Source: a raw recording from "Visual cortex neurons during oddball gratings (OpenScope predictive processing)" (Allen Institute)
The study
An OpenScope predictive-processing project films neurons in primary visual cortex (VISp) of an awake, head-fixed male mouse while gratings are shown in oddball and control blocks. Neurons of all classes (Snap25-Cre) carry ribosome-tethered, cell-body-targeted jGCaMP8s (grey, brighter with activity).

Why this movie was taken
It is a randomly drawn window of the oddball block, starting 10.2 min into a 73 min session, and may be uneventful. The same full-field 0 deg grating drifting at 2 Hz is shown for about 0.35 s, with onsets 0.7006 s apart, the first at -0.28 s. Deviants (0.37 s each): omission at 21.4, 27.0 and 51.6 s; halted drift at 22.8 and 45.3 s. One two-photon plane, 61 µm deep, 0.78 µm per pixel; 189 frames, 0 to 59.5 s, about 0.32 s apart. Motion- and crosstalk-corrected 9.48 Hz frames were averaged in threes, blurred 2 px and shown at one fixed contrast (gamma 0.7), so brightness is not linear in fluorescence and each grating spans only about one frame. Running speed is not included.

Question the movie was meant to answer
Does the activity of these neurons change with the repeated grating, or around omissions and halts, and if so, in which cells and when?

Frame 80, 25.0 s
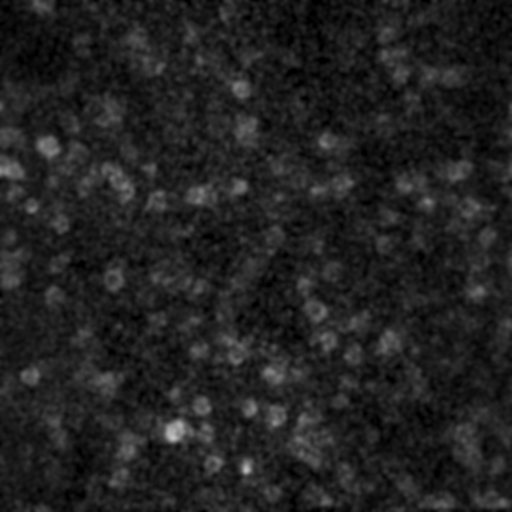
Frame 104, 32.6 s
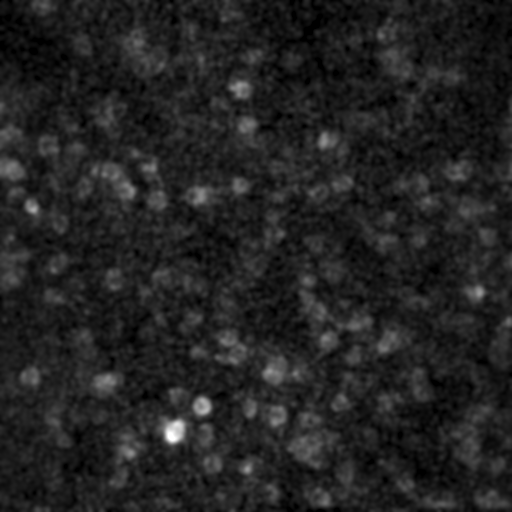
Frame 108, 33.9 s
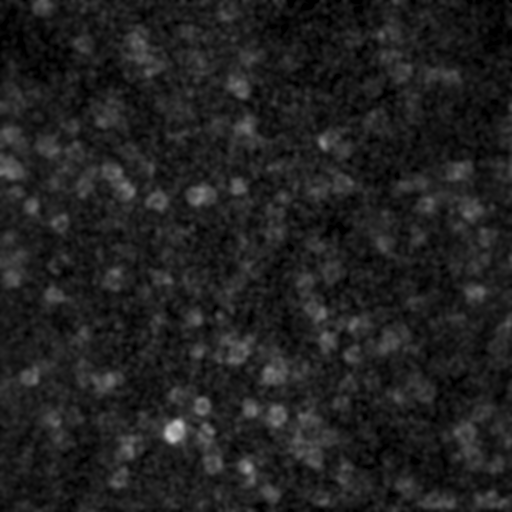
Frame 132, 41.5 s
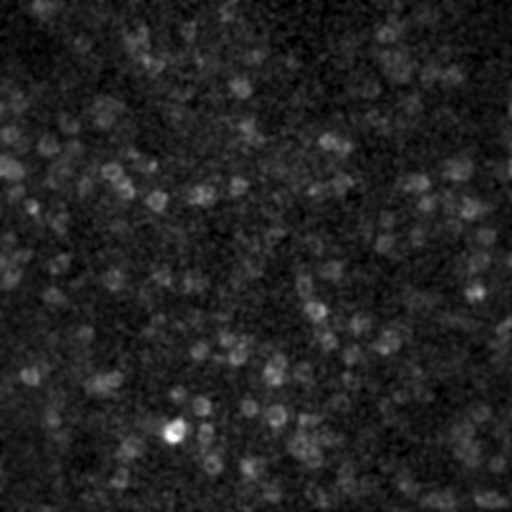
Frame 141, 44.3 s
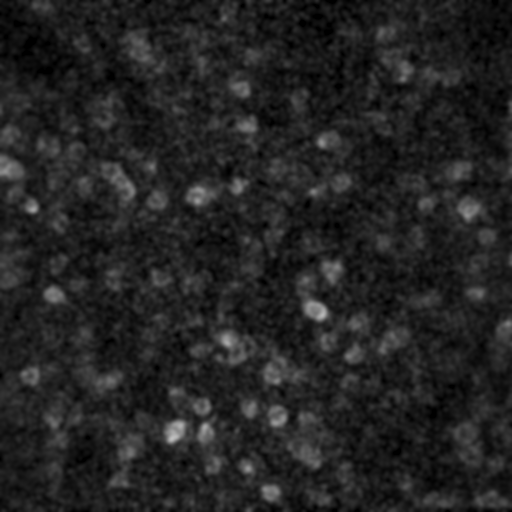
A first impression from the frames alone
An overlapping group of superficial neurons brightens in the second after all three omissions. Seen in the movie (notes 6, 7 and 15): rises follow the omissions at 21.4, 27.0 and 51.6 s and wane in under about a second. Several begin before the next grating, so that grating cannot drive them. The summary reports 16 of about 158 sites after the first two omissions and a held-out rise after the third, about three times larger than after any ordinary onset. Established elsewhere: VIP cells can ramp when expected images are omitted. Inference: this is a prediction-related signal, a response to a longer grey gap, or arousal or movement set off by the omission. The spatial scatter and weaker events without a deviant (8.5-9.2 and 57.9 s) leave the route open.

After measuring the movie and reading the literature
Some visual neurons fire when a grating is missing
In one mouse watching the same striped pattern again and again, a scattered set of surface neurons brightened every time a pattern was skipped, and a few of them, most clearly one small cell, stayed quiet when a pattern was skipped from a random sequence.

Running and pupil are not in these data, and no control block recorded after the oddball block is available. The cause of what follows is therefore untested.

When one grating is left out of a run of identical gratings, a scattered subset of superficial V1 cells brightens. Eleven of 174 sites, chosen from the first two omissions, responded at four of four held-out omissions in two windows 16 minutes apart, each time above every ordinary onset. The rise appears about 0.4-0.7 s after the expected onset and peaks near 0.7-1.0 s, probably before the next grating acts. The observation is real, with limits. Only 4 of the 11 beat their own ordinary range at all three window2 omissions. With shared activity regressed out and the lead cell removed, three of four held-out omissions stand out.

In the random-order block the same gaps gave a weaker group response, inside the ordinary range at five of five omissions but always positive. Block dependence is firm only for a few cells. The small lead cell rose 1.7 to 4.0 z at six of six oddball omissions and not at five of five control ones, under every analysis choice tried. Sites 105 and 128 behave alike on average. Sites 6, 20 and 164 respond in both blocks and look like gap responders. Without the lead cell, the group contrast is thin and reverses after regression. A longer gap alone thus fails for the lead cell, and may explain much of the rest.

Prediction and adaptation cannot be separated, because the random block removes both. Responses did not grow with the number of gratings since the last deviant. Arousal remains serious: background rises at oddball omissions and the lead cell follows it moderately. Yet equal background rises at ordinary onsets and control halts barely move that cell. Halts mostly do little, but one halt in window2 drove the lead cell (2.21 z) and one control halt drove the group (1.32 z).

Processing is an unlikely source. Alignment is sub-pixel, and results hold in gamma space and without ring subtraction. Three-frame averaging and 2 px blur coarsen timing but cannot create omission-locked rises. One-minute excerpts limit the count to six and five omissions.

The record has no paper. Garrett and colleagues showed VIP omission ramps with familiar, not novel, images in trained mice (PMC7043888). What is left as new is the within-session, same-cell contrast between a repeated and a random block. The decisive test is every session omission at 9.48 Hz with running and pupil regressed, against control blocks recorded before and after.

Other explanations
1. Arousal or running set off by the omission (about 0.3 as main cause). For: cell-free background rises at oddball omissions (0.4-2.34 SD) and less at control ones (-0.03 to 0.74); ROI 0 correlates with it (r 0.43-0.48) and shows long state-like rises in window3. Against: ROI 0 gives -0.94 to 1.22 z at all 12 ordinary onsets with background rises >=0.95 SD, and 0.54, 1.14, 0.49 at control halts with larger rises (1.62-1.98 SD); regressed, it stays 1.08-2.56 at 6 of 6 oddball omissions and negative at 5 of 5 control ones. But the regressed main omissions 1 and 2 (1.19, 1.08) fall below the ordinary maximum (1.67).

2. Response to the longer grey gap in any context. For: sites 6, 20 and 164 respond in both blocks (site 6 at 4 of 5 control omissions above its 95th percentile); sites selected on control omissions also predict oddball ones (0.8-0.98, 0.49-1.10). Against: nothing in ROI 0 at 5 of 5. Likely for a good part of the group (about 0.5 of it).

3. Adaptation or disinhibition after identical gratings. Predictability and repetition change together, so inseparable. Response did not grow with gratings since the last deviant: >=31, 5, 8, >=10, 13, 17 gave ROI 0 1.67, 2.03, 3.01, 4.04, 3.94, 3.48, which fits neither slow adaptation nor slowly built expectation; either could saturate within five gratings.

4. General deviant response. Mostly against: group small at window1-2 halts (-1.00, 0.19, 0.35, 0.49) and orientation changes (-0.48 to 0.03). Exceptions: ROI 0 at the 41.9 s halt 2.21 (ordinary maximum 1.66), and the group at the 43.0 s control halt 1.32 (maximum 0.92).

5. Session order: the control window came 6 min before oddball window1. About 0.1, untestable here.

6. Motion, display, averaging or selection artefact: about 0.02.

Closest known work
Nearest: PMC7043888 (opened; Garrett 2020). Same: superficial visual cortex VIP cells ramp when an expected image is omitted with familiar images and little with novel ones; image-evoked dynamics not explained by running or pupil. Differs: rewarded task, images familiar over many sessions, VIP line. It leaves open whether the switch to stimulus-suppressed dynamics needs task and reward or can follow passive exposure. Left as new here: the same cells compared between a repeated-grating and a random-order block in one session, with an omission response in one block only for a few cells.

PMC12094227 (opened): visual cortex omission signals are ramps from the preceding offset, read as an image after-effect, strongest in VIP; favours rivals 2 and 3.

PMC11787536 (opened): VIP omission signals carry running- and pupil-related content; favours rival 1.

PMC10849505 (opened): L2/3 rise at an omitted element after multi-day training, no separate omission cells clearly identified.

PMC4537103 (opened): late rebound after brief grating flashes, not evident above 200 ms; poor match for 350 ms gratings.

PMC13648692 (opened) and PMC12803279 (opened): V1 oddball studies, no omission passages found. PMC11620744 (abstract only): auditory VIP cells respond to omission of an expected repeat when awake.

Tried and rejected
Block specificity of the whole group: rejected as a firm claim; without the lead cell it fails 5 of 12 window/baseline choices and reverses after regression. Growth with number of repeats: not found. Whole-population mean: not selective. Display gamma and ring subtraction as cause: rejected, same order of responses in gamma space and without rings. Background-matched onsets: do not drive the lead cell. Pseudo-omission selection null across movies: 99.9th percentile 0.52 against a top-12 mean of 1.10-1.69 at real omissions. Any-deviant response: mostly rejected, with two exceptions given under rivals. Latency from the preceding offset versus the expected onset: inseparable, fixed interval. A first segmentation run returned nothing and was redone.

